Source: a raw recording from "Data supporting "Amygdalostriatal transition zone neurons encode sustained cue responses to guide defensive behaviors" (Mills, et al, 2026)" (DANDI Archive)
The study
The authors image calcium in Drd1a- or Drd2-expressing neurons of the mouse amygdalostriatal transition zone (ASt), between amygdala and tail of striatum, to ask how they represent reward and threat cues and how this relates to defensive behaviour.

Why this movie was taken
It is one of many recordings collected to compare reward- and shock-tone trials, unpaired controls and contextual fear conditioning; it was not chosen for what it shows. Trained, freely moving male Drd2-Cre mouse J904, imaged trial 16 of 30, reward-predicting tone. One-photon head-mounted Miniscope; the calcium indicator (unnamed) brightens with activity. Left: fluorescence, mostly out-of-focus glow. Right: local change above each pixel's 30th-percentile baseline, smoothed (1.2 px, 3 frames), diffuse background subtracted; active cells are bright spots, paired light/dark edges residual motion. 140 frames over 28.07 s, about 0.2 s apart, each averaging 3 raw frames; motion-corrected by the authors; bleaching not corrected. Tone from 8.9 s (nominally 10 s); mouse in reward port 10.1-27.1 s; reward delivery not logged. Body speed, from overhead video, is near 0 before the tone and highest around 8.4-11 s. Scale not recorded; view may be rotated or mirrored.

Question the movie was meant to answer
Does local calcium activity in Drd2 neurons change around the reward tone or port visit, and if so where, when and for how long?

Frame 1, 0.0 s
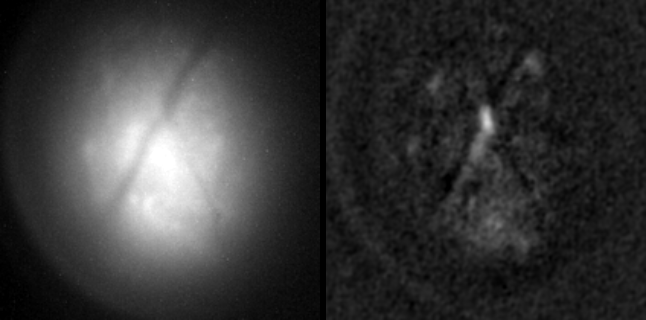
The Drd2-expressing neurons filmed here lie in the amygdalostriatal transition zone, a striatum-like strip beside the amygdala. By analogy with the rest of the striatum, most are probably GABAergic spiny projection neurons, kept quiet by hyperpolarised membranes until cortical, thalamic or amygdalar inputs converge and drive firing. Spikes then let calcium in through voltage-gated channels, and the indicator brightens within a fraction of a second and fades more slowly. Dopamine acting on Gi-coupled D2 receptors would tend to lower their excitability, so a reward cue could suppress as well as recruit them. In this trained mouse, the tone and port visit will test which happens.

Nearly nine seconds before the tone, with the mouse almost still, the population shows little resolvable local activity. Blood vessels, dark because haemoglobin absorbs light, cross and fork over a diffuse glow pooled from many out-of-focus cell bodies and processes. The strongest local signal is an elongated streak at the vessel fork, continuing along one branch; that shape fits a change in vessel calibre or blood content, or a slight tissue shift, better than a firing cell. Fainter patches in the tissue below the fork and toward the upper edges could be weakly active neurons or neuropil, but one frame cannot show whether they are transients.

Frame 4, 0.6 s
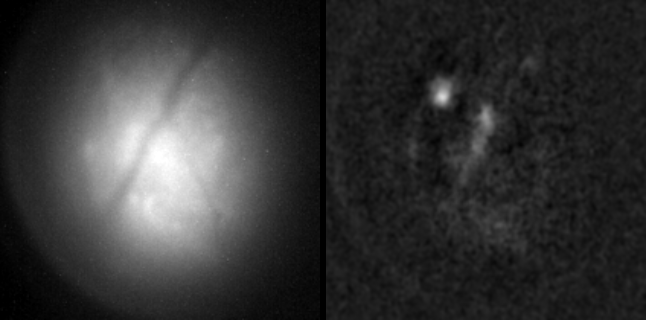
One neuron, or a tight cluster, beside the vessel above the fork has become active. It emerges within 0.2 s as a compact spot, about one soma-width from the faint patch noted there at the start, which was therefore probably a neighbour; it then holds roughly steady to 0.6 s. Its rounded shape, fixed position and lack of a matching dark edge favour a calcium transient over tissue shift. Probably a short burst of spikes opened voltage-gated calcium channels faster than pumps and buffers could clear the calcium. The bright core with a dimmer flank could be a soma with its dendrites, or that neighbour weakly active beside it.

The response is sparse, as expected of striatal-type neurons that need converging input to fire. Coming over 8 s before the tone, it is spontaneous or driven by something unrecorded, so later responses must be judged against such background events.

The tissue below the fork dims, while the streak along the vessel weakens only modestly, persisting in a shape that still fits a vascular or motion signal.

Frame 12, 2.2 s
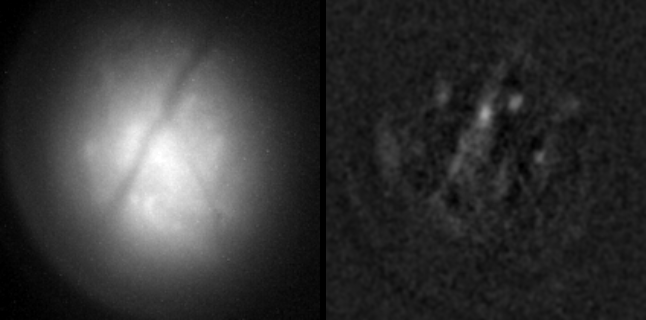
Individual Drd2 neurons are firing in turn rather than together. The first cell's calcium signal holds until about 0.8 s, then fades to a faint remnant by 2.2 s as pumps and buffers clear calcium and the indicator unbinds. Across the vessel, a smaller, sharper spot appears faintly at 0.8 s, is bright from 1.2 to 1.6 s, then falls quickly. A third, beside the fork, emerges at 2.0 s and is still rising at 2.2 s. These staggered, fixed-position transients strengthen the case for neuronal activity, since tissue shift should move many features at once. Each cell probably receives its own brief convergence of inputs; spontaneous activity continues well before the tone.

The vessel-aligned streak lengthens, then broadens and weakens below the fork, still fitting vascular change or motion. Its upper end, however, condenses into a compact spot from 1.6 s, so an active cell beside the vessel may be contributing there.

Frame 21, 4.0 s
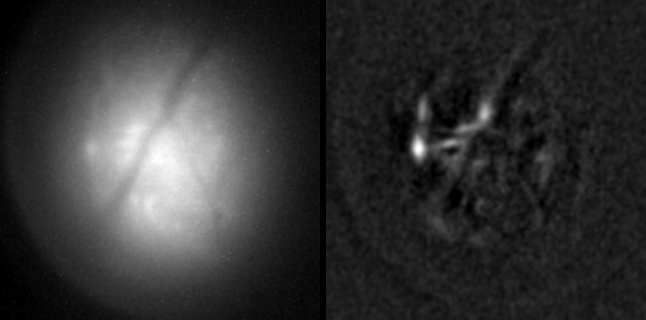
The Drd2 neurons keep firing in staggered bouts, and a new cell at the flank of the field now gives the strongest local signal so far. Left of the vessel, an elongated cell not active before appears by 2.8 s, peaks near 3.2 s and fades through 4.0 s, the quick rise and slower decay expected of a short burst followed by calcium clearance. As it declines, the new cell beside it lights up between 3.6 and 4.0 s, also visible in the raw fluorescence. Two thin streaks appear with it, reaching toward the vessel. They could be dendrites filling with calcium as spikes back-propagate, or neurites of several cells, but slight tissue movement could also outline fibres.

The spot at the vessel fork peaks around 3.4-3.6 s and outlasts the fading lower streak, strengthening the case for a cell there. The small cell on the opposite side brightens at 3.2-3.6 s, but its smearing at 2.8 and 4.0 s suggests movement contributes. All this precedes the tone.

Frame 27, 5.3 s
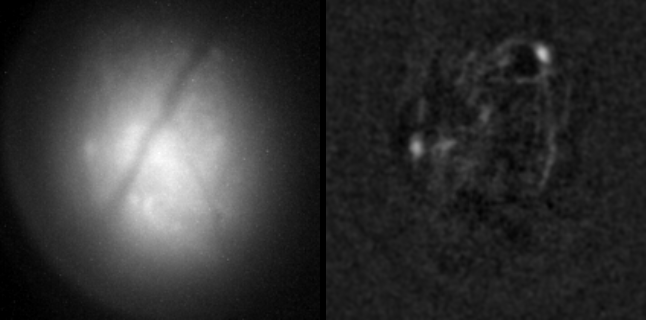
The flank neuron is recovering from its burst while a different Drd2 neuron starts firing far across the field. The flank cell peaks around 4.2 s, then dims steadily but is still visible at 5.3 s, consistent with calcium clearance and indicator unbinding. The streaks reaching toward the vessel and the fork spot fade over the same second. The light/dark edging along the vessel largely disappears by 5.0 s, yet a patch beside the flank cell remains, so movement alone does not explain that signal. Shared timing fits connected neurites or co-activated cells.

The new cell, near the vessel's upper end, is barely detectable at 5.0 s and bright by 5.3 s. With it appear a curved process and a long thin one running down the far side, probably dendrites filling with calcium as spikes back-propagate; the tissue is almost still by then, so movement explains them poorly. Such reach could suggest a cholinergic interneuron, which also expresses D2 receptors in striatum (PMC13201114), but neurites of several cells remain possible.

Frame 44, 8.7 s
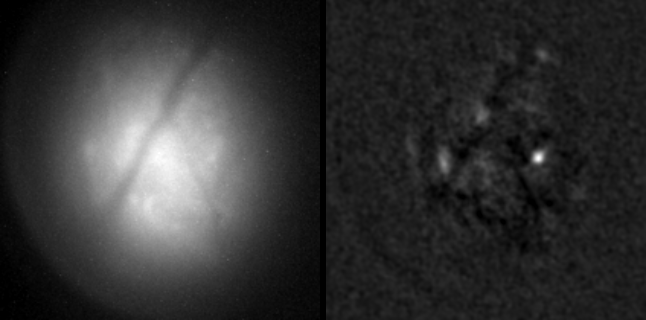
The Drd2 neurons keep firing in staggered bouts, and two cells are active again just before the tone. The cell at the vessel's upper end peaks near 5.7 s and fades over almost 3 s. Across the vessel, the small cell already active near 1.4 and 3.4 s lights up by 6.5 s, stays bright through 7.5 s, dims at 8.1 s and is bright again at 8.7 s, its fourth bout. A neighbour fires at 6.9-7.5 s, and a cell left of the vessel, at or beside the first one seen, is active at 7.3-7.7 s. After a lull at 8.1 s, an elongated cell left of the vessel appears. The mouse starts moving around 8.4 s, so this late activity may accompany movement; the tissue shifts slightly then, and the vessel branch begins to darken.

The main vessel brightens along its length until 6.9 s, probably from altered blood content, calibre or focus. The long processes rise with the upper cell, peak with it near 5.7 s, and are gone by about 6.5 s while the soma keeps more than half its signal. With the tissue almost still, that favours calcium in fine neurites over movement. Whose they are is less certain: in another recording from this mouse the same lines sometimes brighten without this soma, so a second, hidden neuron may own some of them.

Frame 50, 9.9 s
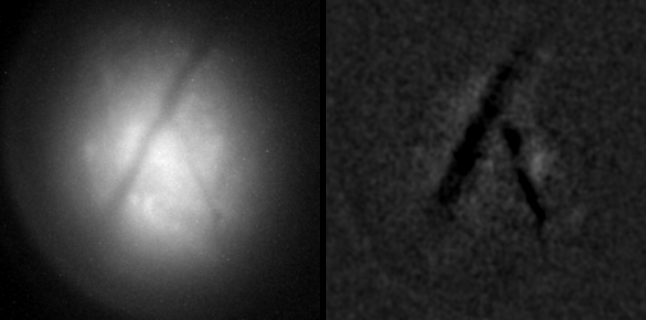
The tone starts at 8.9 s without recruiting a clear set of bright Drd2 neurons; instead, the cells already active quieten as the mouse moves toward the port. The small cell across the vessel holds its calcium signal through 8.9 s, then fades steadily and is lost in a dim patch by 9.9 s, while the elongated cell on the other side is gone by about 9.3 s. These declines fit calcium clearance after firing slows, so D2-receptor inhibition need not be invoked. A broader patch beside the small cell emerges at 8.9 s, is clearest around 9.3-9.5 s and then weakens; it could be a tone- or movement-related response of a deeper cell or neuropil.

From 9.5 s, both vessel arms darken sharply without matching bright edges. The main arm itself loses about 3% of its fluorescence by 10.1 s, against about 1% in tissue farther away, while the tissue flanking the branch barely changes. That favours greater blood absorption or a focus change over sideways shift, and over a diffuse calcium rise in the surrounding tissue.

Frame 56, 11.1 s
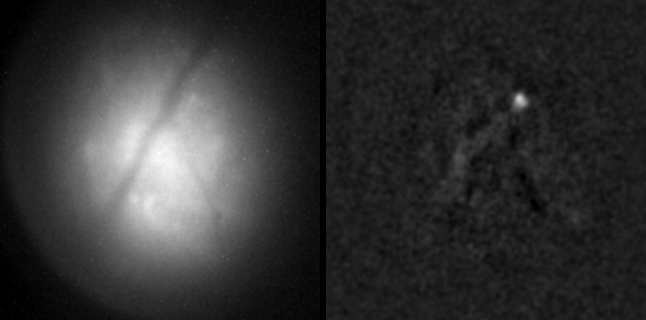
One Drd2 neuron fires strongly as the mouse reaches the reward port, while the rest of the field stays nearly silent. The cell, between the main vessel and the top of its branch, is barely detectable at 10.3 s, just after port entry at 10.1 s. It climbs steeply to a peak around 10.7-10.9 s and is only slightly dimmer at 11.1 s. Its compact, fixed shape fits a burst of spikes loading the soma with calcium faster than it can be cleared. Port entry, expected or delivered reward, and the end of the run are all candidate drivers, as is chance.

The deeper patch beside the branch fades by 10.7 s, and a faint spot farther out also weakens.

Both vessel arms lose most of their darkness between 10.3 and 11.1 s, the main arm first. The vessels themselves brighten while the surrounding tissue hardly changes, so a fading diffuse calcium signal does not explain it. The reversal is rapid for a change in blood volume, and its timing with the end of the run makes a movement-linked focus shift the likelier cause.

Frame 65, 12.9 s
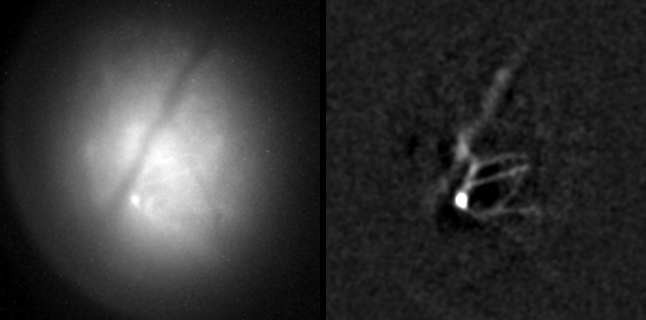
A Drd2 neuron just below the vessel fork fires the strongest burst so far, about 2.5 s after port entry, and its calcium signal reveals the cell's arbor. Its soma, undetected as a transient at 12.5 s, is intensely bright by 12.9 s, in the raw fluorescence too, already well above the brightest earlier cell. Thin branching processes converge on it, most simply dendrites filled with calcium through voltage-gated channels as spikes back-propagate, as shown in striatal spiny neurons in slices (PMC6481990), perhaps helped by a local plateau potential. A fine line lay near the lower branch at 12.3-12.5 s, possibly weak early dendritic calcium. The dark surround probably comes from background subtraction, not inhibited neighbours. Reward consumption could drive this burst, but delivery was not logged.

The port-entry neuron fades from 11.3 s to a trace by 12.5 s, as calcium clears. The main vessel brightens along its length, then narrows by 12.9 s, fitting a focus, blood-volume or diffuse-signal change. A compact spot forms on it near the upper end of the arbor's stem, well below the fork spot seen before the tone, so it says little about a cell there.

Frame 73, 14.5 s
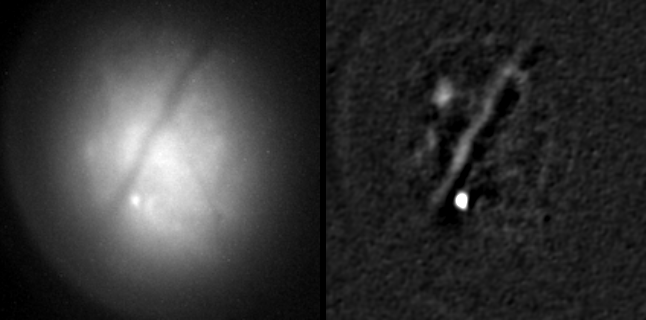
The neuron below the fork is clearing calcium from its dendrites faster than from its soma while the mouse stays in the port. Its arbor holds until about 13.7 s, then the branches fade together; the stem beside the vessel stays visible longest, until about 14.3 s, mainly because it was brightest. By 14.5 s the stem has lost about nine-tenths of its rise, while the soma, which climbed until about 13.8 s, has lost only about a quarter. Thin dendrites have more pump-bearing membrane per unit volume, so they probably empty quickly once back-propagating spikes wane. Lingering somatic calcium or continued weak firing could keep the soma bright.

A second neuron, left of the main vessel's upper part, starts firing as the arbor disappears; it is faint at 14.3 s and brighter by 14.5 s. Its position and outline match the first cell seen at 0.6 s, so it probably fires outside the port visit too. Port-time activity thus remains sparse and staggered.

The main vessel acquires a light edge and a dark flank from 13.5 s as the tissue shifts sideways. The spot on it near the arbor's stem merges into that edge by 14.3 s, so movement probably contributed to it.

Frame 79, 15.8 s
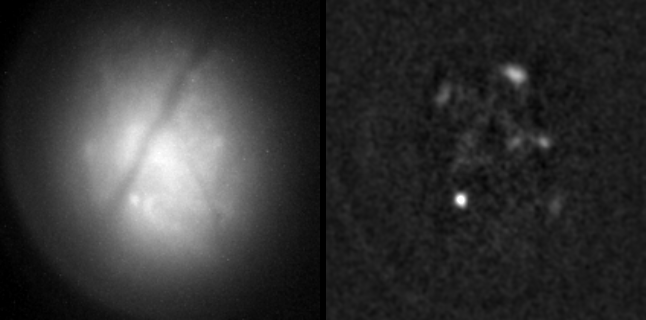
The Drd2 neurons pass activity to a new small set of cells about five seconds into the port visit, while the earlier responders recover. The neuron below the fork keeps losing somatic calcium: its saturated core shrinks steadily and its soma dims in the raw fluorescence. With no sign of its arbor relighting, slow clearance after the burst fits better than sustained strong firing. The neuron left of the vessel peaks around 14.5-14.7 s, then fades.

A cell at the vessel's upper end separates from the vessel edge by 14.9 s. It lies two soma-widths or more from the one active there at 5-8 s, so it is a different neuron. It brightens at 15.5-15.8 s as that edge disappears, so the movement signal cannot explain its rise. Two small cells across the vessel appear together at 15.5 s and strengthen by 15.8 s, perhaps through shared input.

The main vessel's paired edges fade gradually as the tissue settles back. No spot remains at the fork, but a cell there could simply be silent now.

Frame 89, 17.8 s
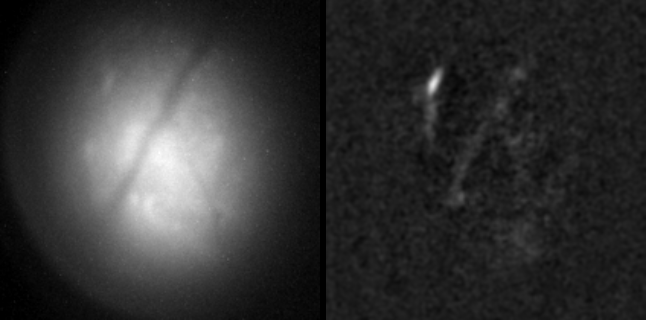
The Drd2 neurons active earlier in the port visit fall nearly silent together, then a different cell fires abruptly about 7.7 s after port entry. The soma below the fork dims smoothly from 15.8 s to a trace by 17.8 s without its arbor relighting, which supports calcium clearance after one prolonged burst. The cell at the vessel's upper end and the two small cells across the vessel also fade, suggesting brief input rather than drive sustained throughout port occupancy.

The new neuron, left of the vessel, is not detectable at 17.4 s but bright by 17.8 s, in the raw fluorescence too. It lies slightly beyond the cell that faded there by 16.8 s, so it is probably a neighbour. A thin process appears with its elongated soma, most simply a dendrite filling with calcium as spikes back-propagate.

The main vessel brightens weakly from 17.2 s, before this burst, so that focus, blood or diffuse-signal change does not readily explain the cell's sudden rise.

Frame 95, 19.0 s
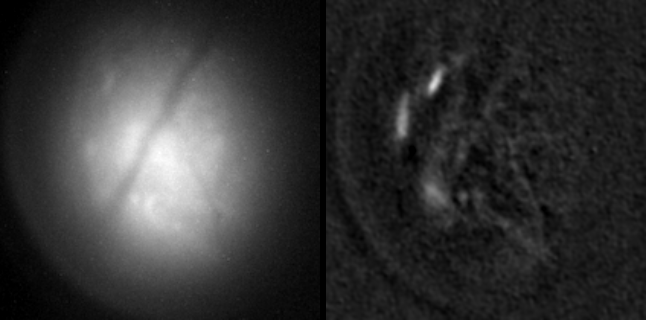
A second Drd2 neuron joins the one that fired at 17.8 s, so two neighbours left of the vessel are now active in overlapping bouts, about 9 s into the port visit. The first soma peaks around 18.0-18.4 s and then dims slowly. Its thin process is almost gone by 18.4-18.6 s, the same process-before-soma order as in the neuron below the fork, and consistent with faster calcium clearance from thin dendrites.

The second cell, farther out, emerges at 18.0-18.2 s and builds gradually to 19.0 s. This slower climb probably reflects continuing spikes adding calcium, perhaps from input shared with its neighbour, though chance overlap is possible.

A broad patch beside the vessel's lower end grows from 18.6 s. The lens edge appears as light/dark arcs at the same time, with fine lines along the branch, so brain movement may produce this patch. The second cell began before those arcs, making movement a poor explanation for its onset.

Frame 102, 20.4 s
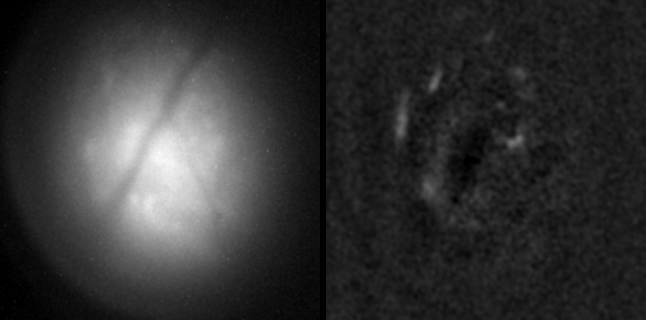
The two neighbouring Drd2 neurons left of the vessel are recovering, while activity begins in another cell about 10 s into the port visit. The first keeps dimming. The second, which started later, holds close to its peak until about 19.2 s and then fades too, though both remain detectable at 20.4 s. Their smooth, overlapping declines fit calcium clearance after firing wanes. The outer cell's later decline matches its later onset, so shared input need not have been simultaneous.

Across the main vessel, near the top of its branch, a small irregular signal emerges at 20.2 s and strengthens by 20.4 s. It sits where the inner of two small cells fired together at 15.5-15.8 s, so probably the same neuron is active again. A fainter spot near the vessel's upper end lies close to the cell that peaked at 16.0 s and may be that neuron firing weakly rather than a vascular signal.

The lens-edge arcs vanish by 19.8 s, yet the patch beside the lower vessel weakens only gradually, so movement alone no longer explains it; a deeper cell may contribute. The lower vessel darkens from 20.0 s, probably through focus, blood volume or diffuse signal rather than neuronal inhibition.

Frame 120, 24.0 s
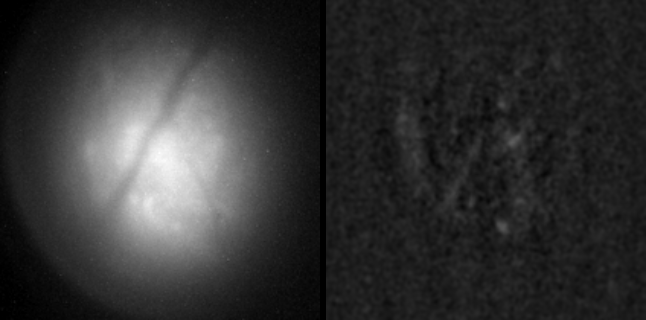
The Drd2 neurons fire in short bouts, mostly in turn but with a brief cluster around 21.2-21.6 s, midway through the port visit. As the signal at the top of the branch weakens, its neighbour farther out, the other cell of the pair active at 15.5-15.8 s, fires sharply, peaks at 21.2-21.4 s with a thin process toward the vessel, and fades by 22.2 s. A cell left of the vessel peaks at 21.2 s and one beyond the branch at 21.4 s, so three cells overlap within a few tenths of a second; shared input or chance could explain that. A compact cell left of the main vessel then has two bouts, at about 22.0 and 22.8-23.0 s, and another between the vessels peaks at 23.6 s, nearly spent by 24.0 s. These signals last about a second, far less than the big burst below the fork, so probably only a few spikes loaded each soma with calcium. The site at the branch top faintly returns at 24.0 s, supporting a repeatedly active neuron there.

The two left-hand neighbours finish clearing calcium by about 23.4 s. A broad band then appears nearby, more like neuropil, deeper cells or tissue movement than a single soma. The lower vessel's darkness has gone by 21.0 s, and a weaker darkening of the vessel comes and goes at about 22-23 s, again a reversible optical change.

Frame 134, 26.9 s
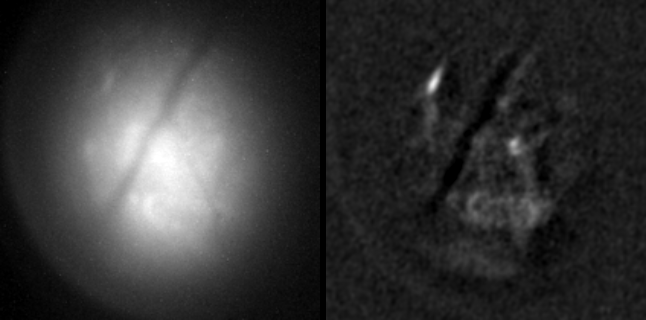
The Drd2 neurons fall almost silent late in the port visit, then at least two become active just before the mouse leaves at 27.1 s. The 24.0 s transients are largely gone by 24.4 s. Two faint spots near the main vessel's upper end, one at the site of the cell that peaked at 16.0 s, weaken by 25.4 s, leaving almost no local activity. The branch-top site is active again from 26.3 s, and a compact soma there, possibly a close neighbour, is brighter at 26.9 s. An elongated neuron left of the vessel, undetected at 26.5 s, is intense by 26.9 s, also in the raw fluorescence. It matches the neuron that burst at 17.8 s in position, outline and trailing process, so the same cell has fired twice about 9 s apart and neither preparing to leave nor port entry alone accounts for it. Its tail is most simply the same dendrite refilling with calcium.

The main vessel looks dark from 25.8 s, but unlike during the approach the tissue around it brightens: fluorescence across the field rises nearly 2% by 26.7 s. That could be a diffuse calcium rise, a focus shift or both. The broad, ringed band below the fork starts by about 26.1 s and strengthens with lens-edge arcs, so brain movement probably contributes, without excluding neuropil activity.

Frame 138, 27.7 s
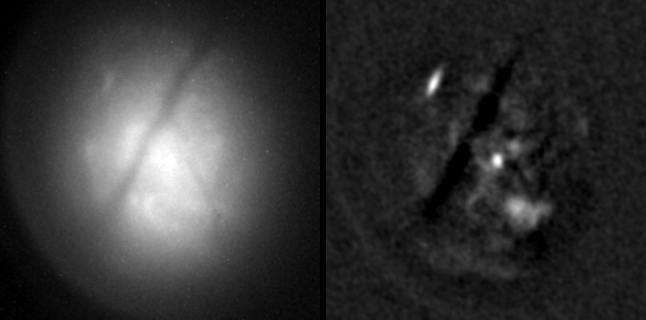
The Drd2 neurons hand activity on again as the mouse leaves the port at 27.1 s: two cells that began firing before exit start to recover, and a third fires after it. The elongated neuron left of the vessel peaks around 27.1-27.3 s and has lost about a quarter of its rise by 27.7 s, while its tail has lost most of its signal. That repeats the process-before-soma order seen earlier and supports a dendrite clearing calcium faster. The branch-top cell fades more, probably after a shorter burst.

Between that cell and the main vessel, a compact neuron emerges at 27.5 s and is intense by 27.7 s, with a faint process toward the lower tissue. It lies several soma-widths from the port-entry cell and from the one active at 23.6 s, so it is a newly recruited neuron, apart from a weak spot at its site near 3 s. Exit could drive it, but one trial cannot exclude chance.

Below, the ringed part of the band fades while its far end condenses into a bright patch. This divergence makes movement alone less likely and favours a deeper cell or neuropil. The main vessel still looks dark against brightened tissue; fluorescence across the field peaked about 3% up at 27.1 s, as tissue movement also grew.

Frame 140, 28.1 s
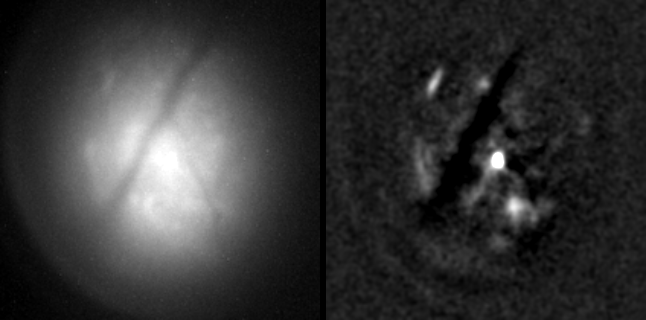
The neuron between the main vessel and its branch is still gaining calcium about a second after the mouse leaves the port, so whatever drives it continues beyond the exit itself. Its soma grows brighter through 28.1 s, also in the raw fluorescence, and the process toward the lower tissue strengthens with it. That joint rise favours a dendrite loaded by back-propagating spikes, although display saturation hides the soma's full brightness.

The elongated neuron left of the vessel keeps dimming and the branch-top cell is lost, consistent with calcium clearance. The lower patch tightens into a rounded spot as its flank fades, strengthening the case for a cell there. A small spot beside the upper vessel also brightens, probably another weakly active neuron. The streaky band along the still-dark lower vessel could be neuropil or tissue shift.

Across this trial, Drd2 neurons fired sparsely and mostly in turn before, during and after the port visit, with no obvious shared tone response. One burst after port entry clearly outshone the rest, but bursts before the tone were about as bright as the one that began just before exit. Several cells fired more than once. Repeated trials are needed to tie any of them to the task.

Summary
Drd2 neurons of the amygdalostriatal transition zone are probably mostly spiny projection neurons, quiet until converging inputs make them fire. Spikes then admit calcium faster than pumps and buffers clear it, so each burst appears as a quick rise and slower fall.

Single cells took turns from 0.2 s to 8.7 s, before the tone. At tone onset (8.9 s) no clear set of cells was recruited, and the active cells faded by 9.9 s. One neuron fired just after port entry, peaking near 10.8 s. A neuron below the vessel fork then gave much the strongest burst: bright by 12.9 s with its arbor visible, its soma fading from about 14 s to a trace at 17.8 s. Other cells followed at 14.5, 15.8, 17.8-19.0 and 21-24 s, several of them repeat performers. After near silence around 25.4 s, two sites became active before port exit (27.1 s), one of them the cell that burst at 17.8 s, and a new cell fired after it, still rising at 28.1 s. Vascular, focus and motion signals accompanied this throughout.

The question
Partly. Local calcium did change around the port visit, in scattered single cells rather than across the population: between the vessels after entry (10.3-11.9 s), below the fork (12.7-17.8 s), left of the vessel (17.6-20.8 s), and left of and between the vessels around exit (26.3-28.1 s). Most transients lasted one to three seconds; the longest lasted about five. No clear tone-locked response appears at 8.9-9.9 s; one broad patch is ambiguous because running began near 8.4 s. One small cell across the vessel fired four bouts before port entry (about 1.4, 3.4, 7 and 8.9 s) and none afterwards, a possible suppression that one trial cannot separate from chance. Pre-tone transients, some as bright as most port-time ones, show that timing alone does not establish a link. Field-wide fluorescence changed only about 1% around the tone but rose about 3% by port exit, together with movement; that could hide a diffuse calcium signal. Reward delivery is unlogged, and one trial cannot separate reward from movement or chance.

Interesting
1. Fine processes lit with the soma below the fork at 12.9 s and faded first: by 14.5 s the stem had lost about nine-tenths of its rise, the soma a quarter. The elongated left-hand cell did the same in both its bursts. Because these are fractions of each peak, a detection limit alone does not explain it. Dendrite diameter can alter calcium decay (PMC4107854), so faster clearance from thin dendrites is plausible. Fairly sure they are neurites, less sure why they fade first. Test: two-photon imaging of soma and dendrites with known spike trains.

2. The neuron below the fork stayed visible for about five seconds. Its signal fell by half in about 1.4 s, near the slow end of the other cells (0.4-1.4 s), but it climbed for over a second and reached more than twice any other measurable peak, so a longer, stronger burst explains most of its duration. Dendritic plateaus in spiny neurons usually last 0.2-0.8 s (PMC4166350), so one plateau would not suffice; a different Drd2 cell type, such as a cholinergic interneuron, remains possible. Low confidence about cause. Test: trial-by-trial comparison, slice recordings and post hoc ChAT staining.

3. The main vessel looked dark twice, for different reasons. During approach (9.5-11.1 s) the vessel itself dimmed by about 3% while tissue farther away changed by about 1%, fitting a focus or blood change. Around exit (25.8-28.1 s) it mainly stood out because the surrounding tissue brightened, which could be diffuse calcium or a focus shift with movement. The vessel also darkens in another recording from this mouse with no tone logged, so the effect is not specific to the reward tone. Confident of the difference, unsure of cause. Test: a calcium-insensitive reference fluorophore, isosbestic imaging and head accelerometry.

